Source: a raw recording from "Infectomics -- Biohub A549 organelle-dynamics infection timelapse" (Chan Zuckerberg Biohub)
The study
Live A549 human lung adenocarcinoma cells carrying a fluorescent organelle reporter were imaged in 3D over time on Mantis, a label-free and light-sheet microscope, either uninfected or infected with Zika or dengue virus (MOI 5 for this marker). The collection follows organelle dynamics with and without infection.

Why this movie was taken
It is one of 12 uninfected control fields for this marker (no virus or vehicle added). Top: fluorescence, green = G3BP1, a cytosolic protein that gathers in stress granules. The archive lists a viral sensor (magenta), but this well shows only background there, so its cells appear to lack it. Bottom: label-free phase of the same field, one plane. 0.183 µm per pixel; 44 frames, 27.6 min apart, from 4 h to 23.8 h after the other wells were infected (taking the archive's 'hours post perturbation' as the first frame). Fluorescence is a projection that may not span the cells' whole depth, at gamma 0.7 and fixed contrast; the brightest parts can saturate. Bleaching, drift and focus are uncorrected. Fields of one well may overlap. The field was not chosen for what it shows and may be uneventful.

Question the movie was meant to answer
How do G3BP1 distribution and cell shape, behaviour and number behave over about 20 h without virus, as a baseline for the infected wells?

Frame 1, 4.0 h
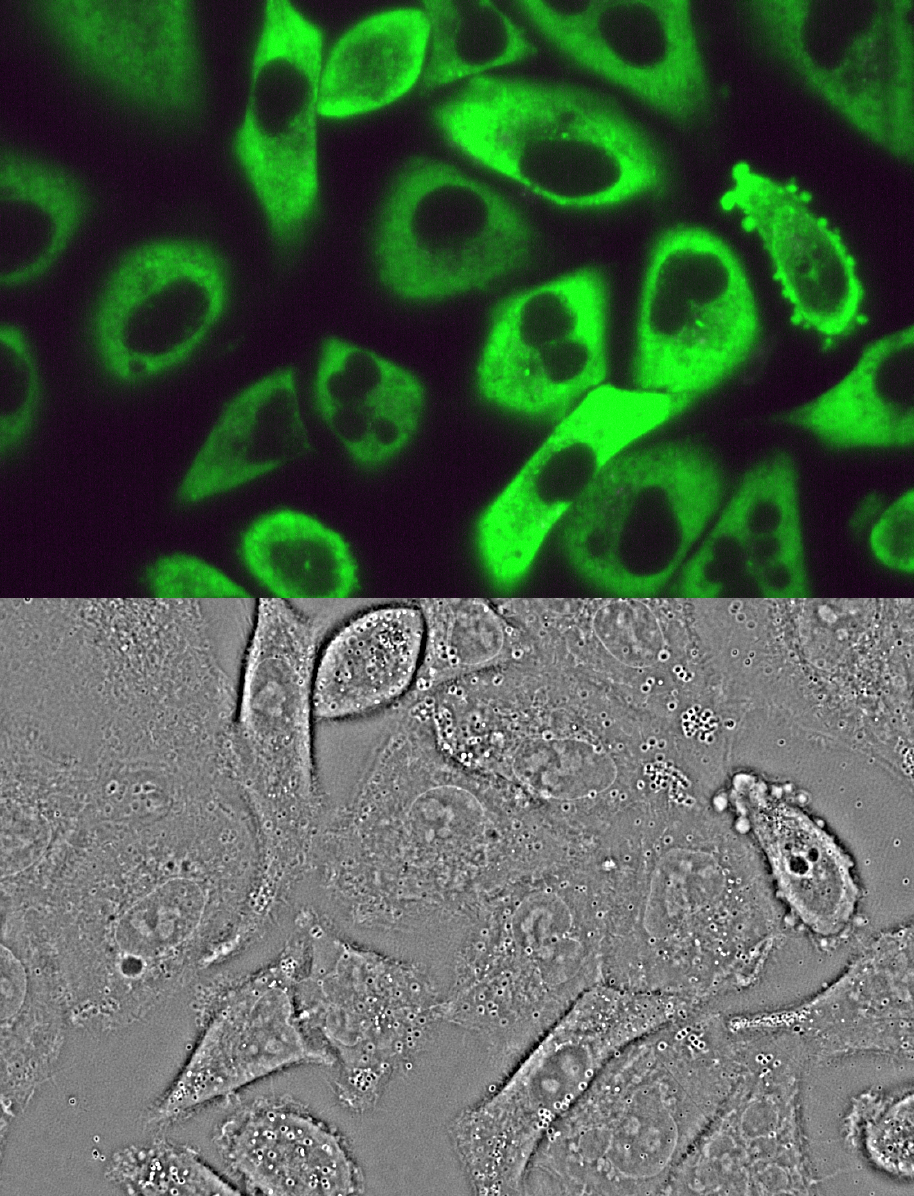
These uninfected A549 lung adenocarcinoma cells keep G3BP1 dispersed, the expected state when translation is running. G3BP1 is an RNA-binding protein; in other work, stress that stalls translation initiation releases mRNA from polysomes, and G3BP1 binds it and condenses into stress granules within tens of minutes. Flaviviruses are known to interfere with this response, so these cells set the baseline for how often granules form, and how cells move, divide or die, without virus.

Here G3BP1 fills the cytoplasm smoothly and is largely excluded from nuclei, whose nucleoli show in phase. Two neighbouring cells hold one or two tiny bright foci beside the nucleus, too few to indicate a general stress response; whether they are small granules or other aggregates is unclear. Neighbours differ severalfold in brightness, probably from uneven reporter expression and cell thickness.

Several cells have lobed nuclei or several separate nuclear compartments, suggesting earlier faulty divisions, common in aneuploid cancer lines. Most are flat and spread, with small refractile vesicles or lipid droplets. One narrow cell is covered in G3BP1-filled blebs, so its cortex is contracting and cytosol is pushing out the membrane. It could be dying, respreading after division or moving by blebbing; later frames should distinguish these.

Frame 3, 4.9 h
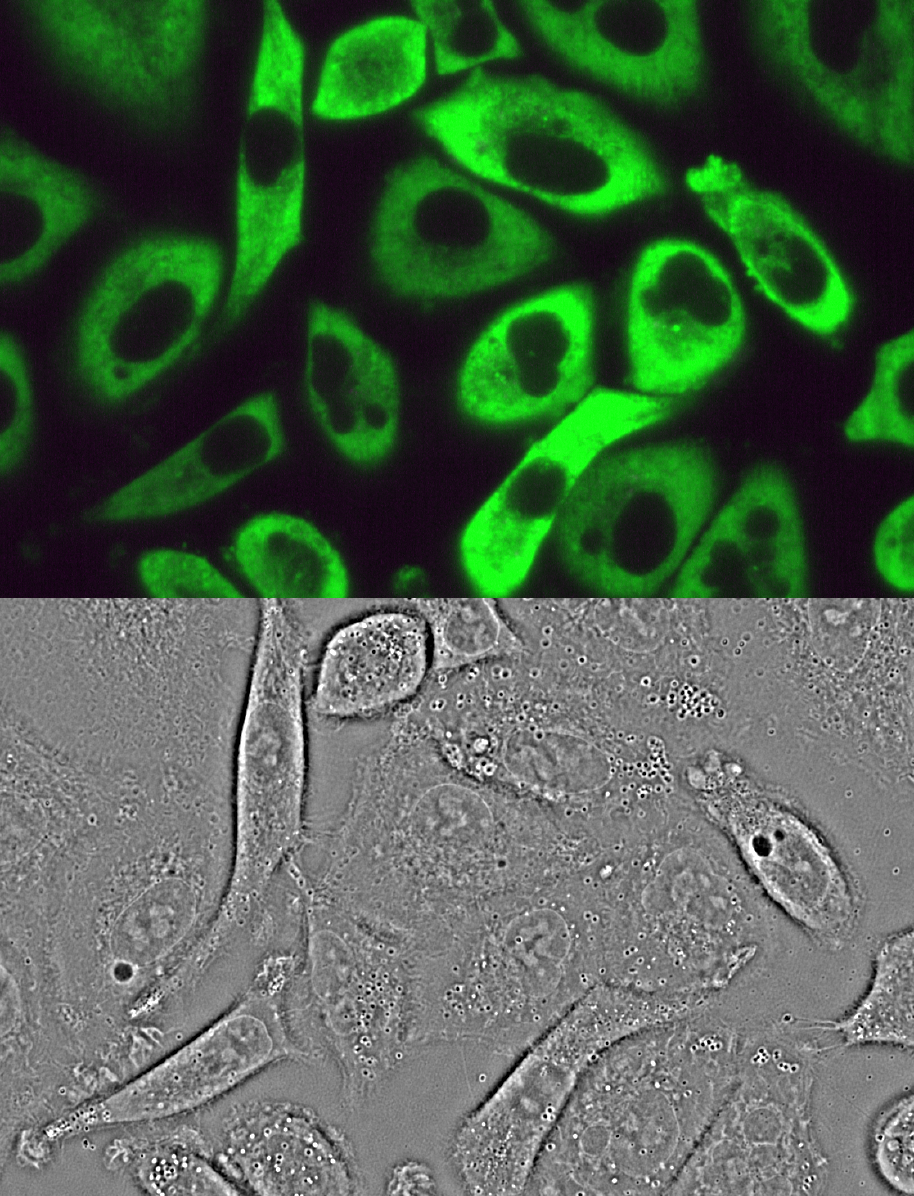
The blebbing cell is regaining control of its cortex, which argues against death. By 4.5 h most of the blebs along its flanks have been reabsorbed, and a cluster remains at one pole. The cell stays intact, with a clear nucleus and dispersed G3BP1. Blebs retract when actomyosin reassembles beneath the bare membrane. The blebby pole has pushed out by about 4 µm since 4.0 h while the opposite end has stayed nearly in place, so it is more likely an extending, perhaps bleb-driven, end than a contracting rear.

Its neighbours are migrating. The triangular cell draws away from its contact and stretches into a spindle with a ruffled tip, while another cell retracts its long tail between 4.5 and 4.9 h, leaving thin fibres, as when rear adhesions release.

One correction: some "separate" nuclear compartments now join into a lobed outline, so they are probably lobes of one nucleus linked outside the imaged depth. One G3BP1 focus persists in a nuclear indentation without multiplying, perhaps a perinuclear aggregate. No widespread granules form.

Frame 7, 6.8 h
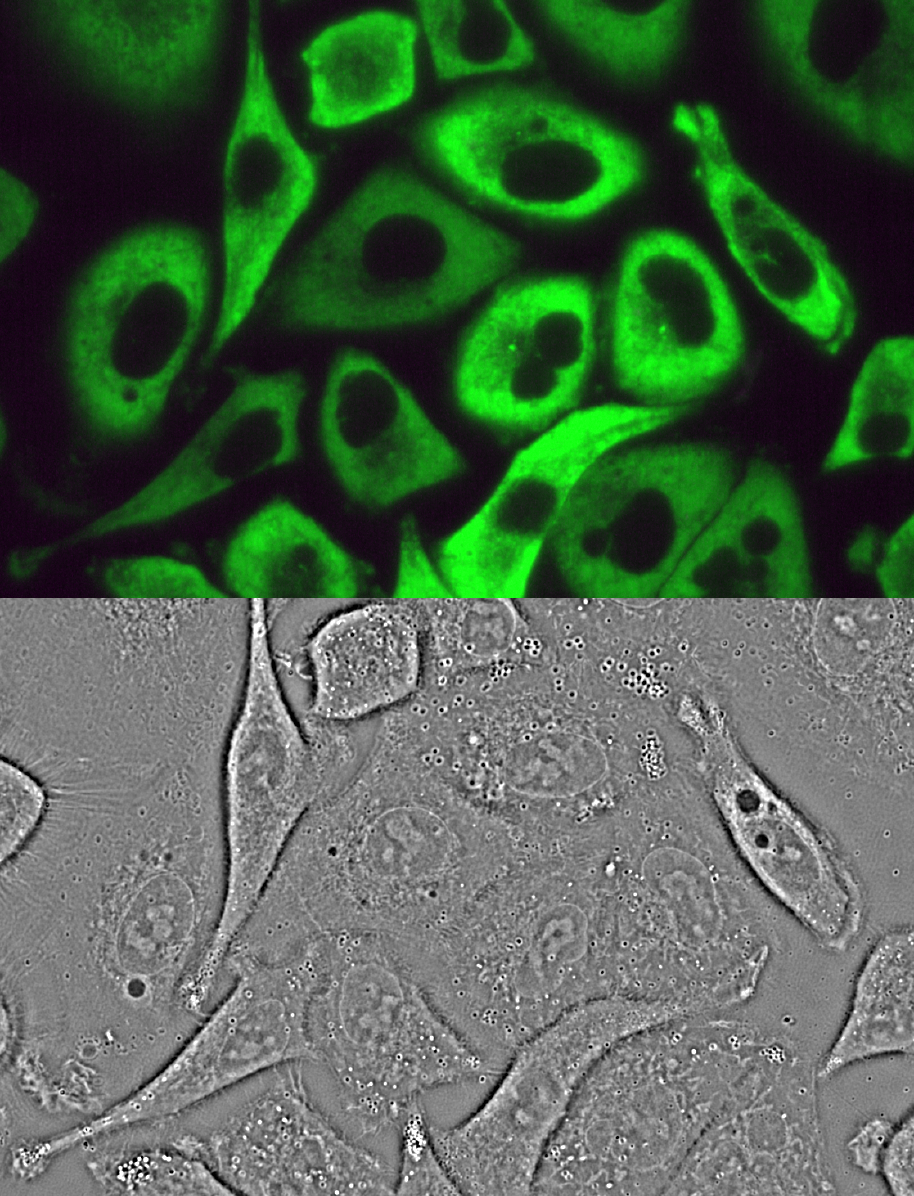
The control cells spend these two hours migrating and respreading, and G3BP1 stays dispersed, so the mechanical remodelling triggers no visible stress-granule response. One small cell rounds up partly by 5.8 h, then by 6.3 h spreads a broad wedge away from its nucleus, as expected when actin protrusion sets a new front. Its nuclear profile is now a single oval, supporting the earlier correction.

In two cells, the G3BP1 foci persist as one or two points beside the nucleus while one nucleus goes from notched to apparently bilobed. A stable focus facing the notch suggests an aggregate near the centrosome, though no marker confirms this.

The formerly blebbing cell narrows and smooths its flanks while its blebby pole extends by about another 10 µm; the opposite end, with a thin, folded margin, hardly moves. The cell is therefore elongating through that pole, which makes it an advancing end rather than a rear.

At the left edge, a flat cell abruptly retracts between 6.3 and 6.8 h, leaving a fan of retraction fibres. It may be rounding for mitosis or merely contracting.

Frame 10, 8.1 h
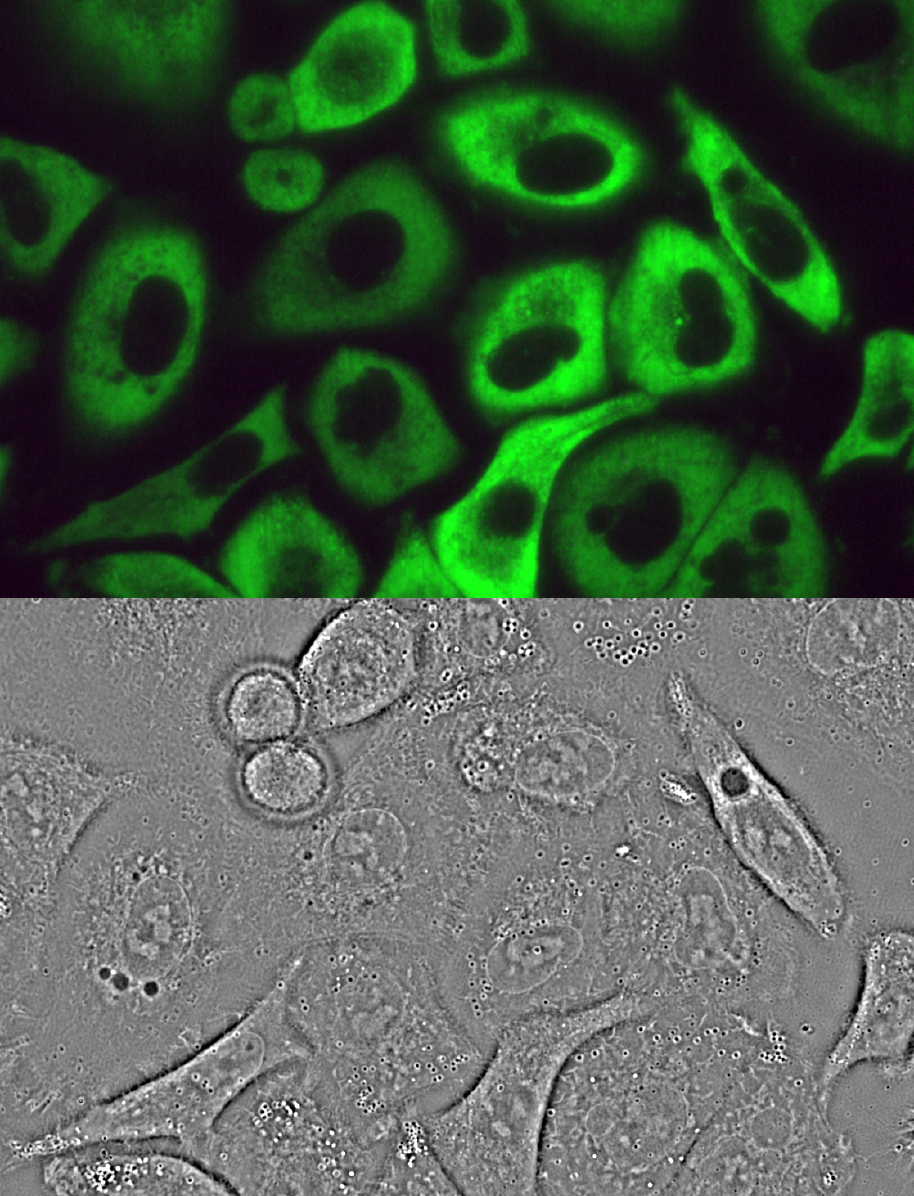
One cell divides in this interval. The spindle-shaped cell retracts its lower tail, and by 7.2 h its dark nuclear void is gone and G3BP1 fills the body evenly, as expected once the nuclear envelope breaks down and cytosolic protein mixes with the nuclear contents. It is a sphere at 7.7 h and two round daughters at 8.1 h. The small dark centre in the lower one is probably a nucleus reforming and excluding G3BP1 again. The process leaves no visible granules, so G3BP1 redistribution here reflects mitosis, not stress.

The retracted cell at the left edge was not entering mitosis: it respreads from 7.2 h into a flat cell with a clear nucleus.

One perinuclear focus is lost from view as its nucleus changes from bilobed to elongated; it may have dispersed or left the imaged depth. The neighbour's focus persists. The formerly blebbing cell smooths further and its blebby pole stops extending, so its elongation has paused and has not become sustained migration.

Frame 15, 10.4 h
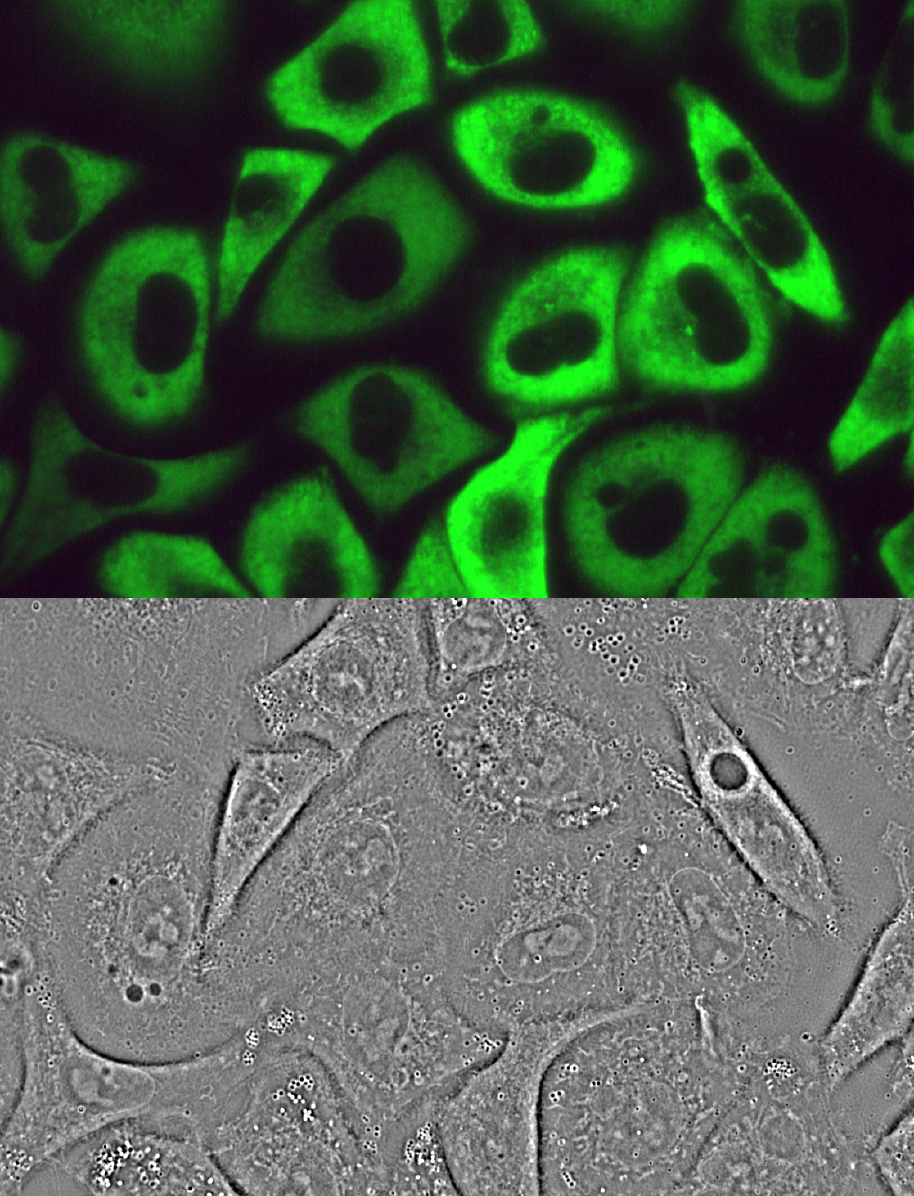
A second cell divides. The large flat cell at the upper right corner still has a clear nucleus at 9.1 h, is a rounded body full of G3BP1 with an irregular dark central band at 9.5 h, probably aligned chromosomes, and is two cells with G3BP1-free nuclei by 10.0 h. A narrow, dense contact joins them, probably around the midbody, so this flat cell goes from intact nucleus to daughters in under an hour.

The first pair complete their return to interphase. By 8.6 h each has a G3BP1-free nucleus, which confirms that the nuclear envelope had reformed. By 9.1 h both are spreading and pulling apart, joined by a thin strand that persists at 9.5 h and is gone from view by 10.0 h, probably an intercellular bridge or a retraction fibre. One daughter leaves the field; the other becomes a wedge with a long tail squeezed between larger cells.

The formerly blebbing cell stays almost in place while a round, G3BP1-free compartment beside its nucleus widens from about 5 to nearly 7 µm, continuing growth from about 3 µm at 4.0 h. Its sharp phase contrast differs from that of the nucleus, so it is probably a swelling vacuole, perhaps macropinocytic or endolysosomal.

The lower-left spindle spreads into a broad, branched cell, and its G3BP1 dims, as expected from thinning. The notch focus persists, with no general granule response.

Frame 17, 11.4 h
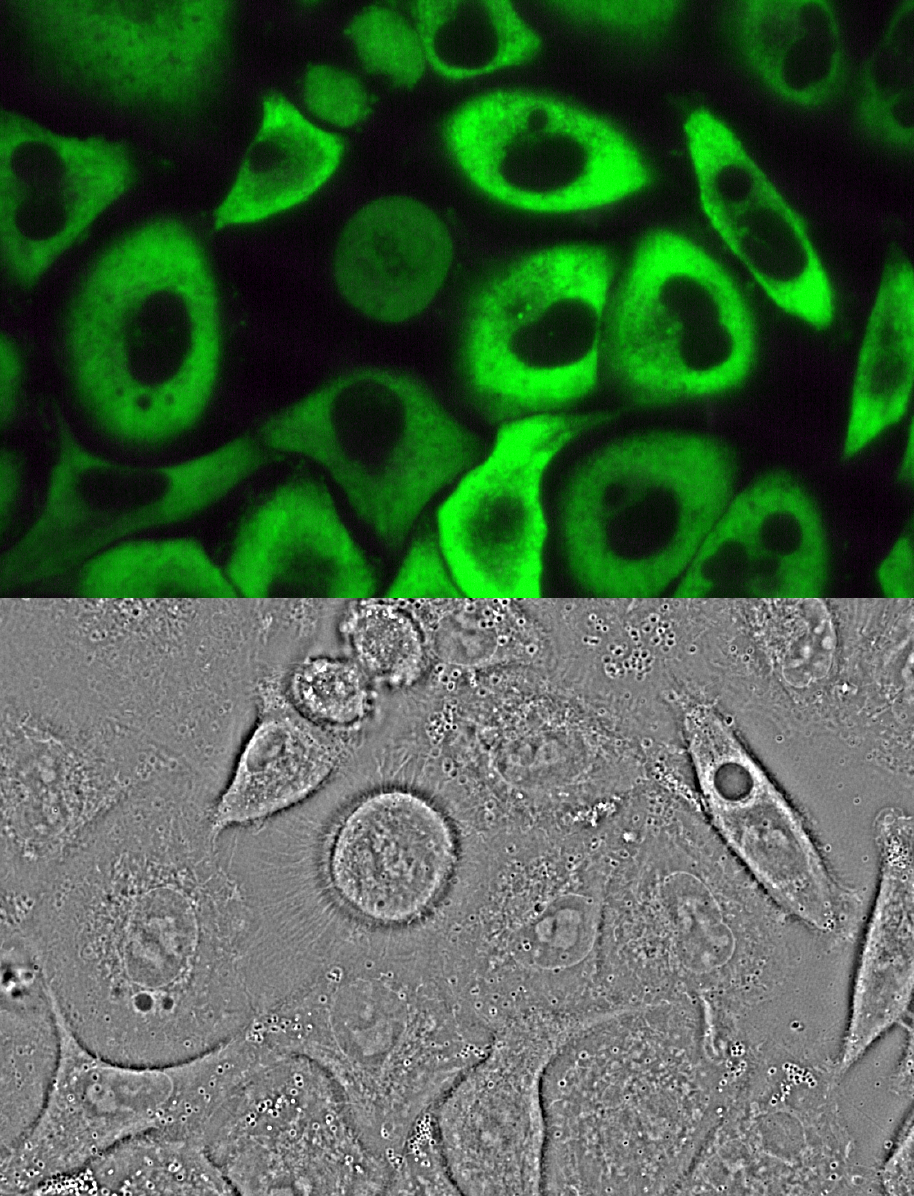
Two neighbours enter mitosis almost together. The brighter one still has a nucleus at 10.4 h, is a smooth ovoid with G3BP1 throughout at 10.9 h, and has become two round daughters by 11.4 h, so it goes from visible nucleus to separation within about 55 min.

The flat, dim cell beside it shows the order of entry. At 10.9 h its nucleoli and nuclear outline have faded in phase while the nucleus still excludes G3BP1: probably prophase, with the envelope still a barrier. By 11.4 h it is a sphere anchored by radial retraction fibres, and G3BP1 has entered the nuclear space around faint dark central patches, probably condensed chromosomes. It stays dim when rounded, so low reporter level, not just thinness, explains its dimness.

The earlier wedge-shaped daughter retracts its tail as these neighbours round up, perhaps because contacts were lost. Tiny perinuclear foci are visible again in the cell left of the notch-focus cell, whose own focus is now faint; no general granule response follows.

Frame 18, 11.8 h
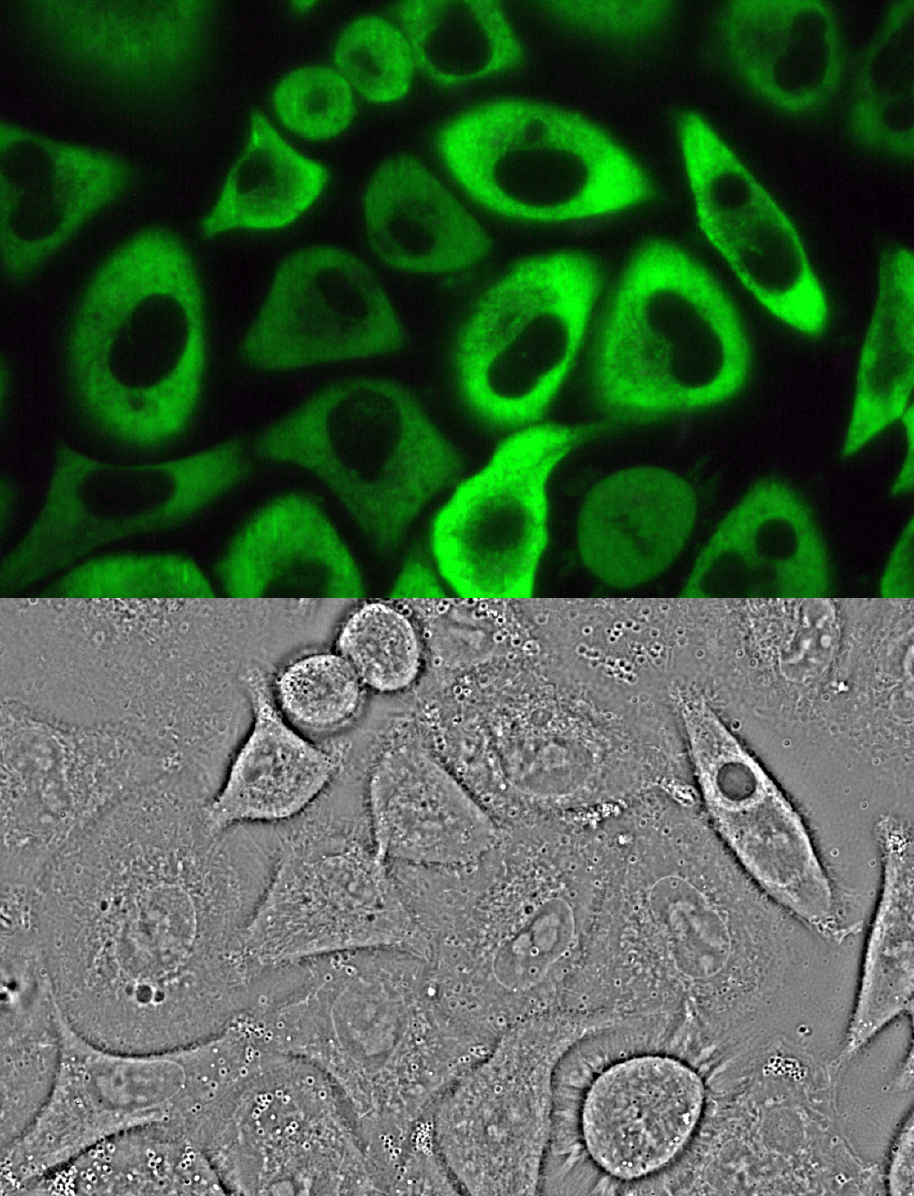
The flat, dim mitotic cell completes division within one frame interval. Its two daughters already have small, irregular nuclei that exclude G3BP1, so their envelopes have reformed enough to act as barriers. They have also spread into wedges, while the brighter pair, born at least as early, stays round despite having rebuilt G3BP1-free nuclei. The dim mother kept many radial retraction fibres, which probably gave her daughters ready adhesion tracks; the brighter pair may have had fewer. That pair's rough, probably blebbing surfaces have smoothed, as expected when cortical contractility falls after cytokinesis.

A third cell, beside the bright tailed cell at the bottom, enters mitosis. It goes from flat with a clear nucleus to a fibre-anchored sphere, with G3BP1 throughout except an irregular central dark band, probably condensed chromosomes gathering into a metaphase plate.

The perinuclear foci fade again, and no granules accompany these divisions.

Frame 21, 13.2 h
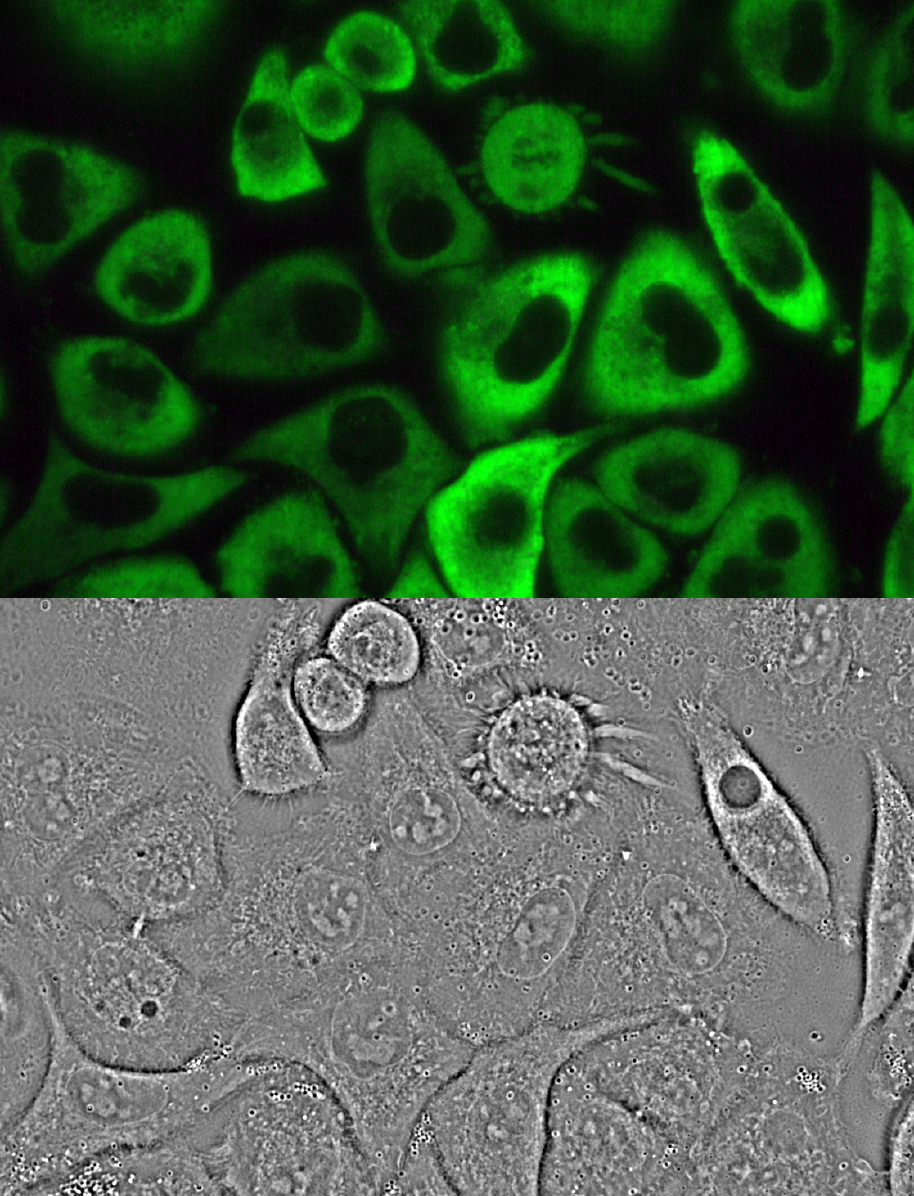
Division continues through this field, with two more cells completing mitosis and another entering it. The metaphase cell at the bottom elongates with a rough cortex by 12.3 h, and by 12.7 h its daughters are flat with G3BP1-free nuclei. The large oval cell on the left runs slightly later: sphere at 12.3 h, blebbing daughters at 12.7 h, spread cells with irregular re-forming nuclei at 13.2 h. Its two conspicuous dark vesicles both end up in the lower daughter, so these organelles are partitioned by position, not split evenly.

The bright upper cell rounds within one interval onto G3BP1-filled retraction fibres, its central dark bands probably aligned or just-separating chromosomes. It dims as it rounds, probably because G3BP1 enters the nuclear space and the imaged depth misses part of the sphere; this weakens my earlier claim that rounding proved low reporter level.

The dim pair now show rounded nuclei with nucleoli, while the earlier bright pair remain round nearly two hours after separating. Only tiny perinuclear specks persist, without general granule formation.

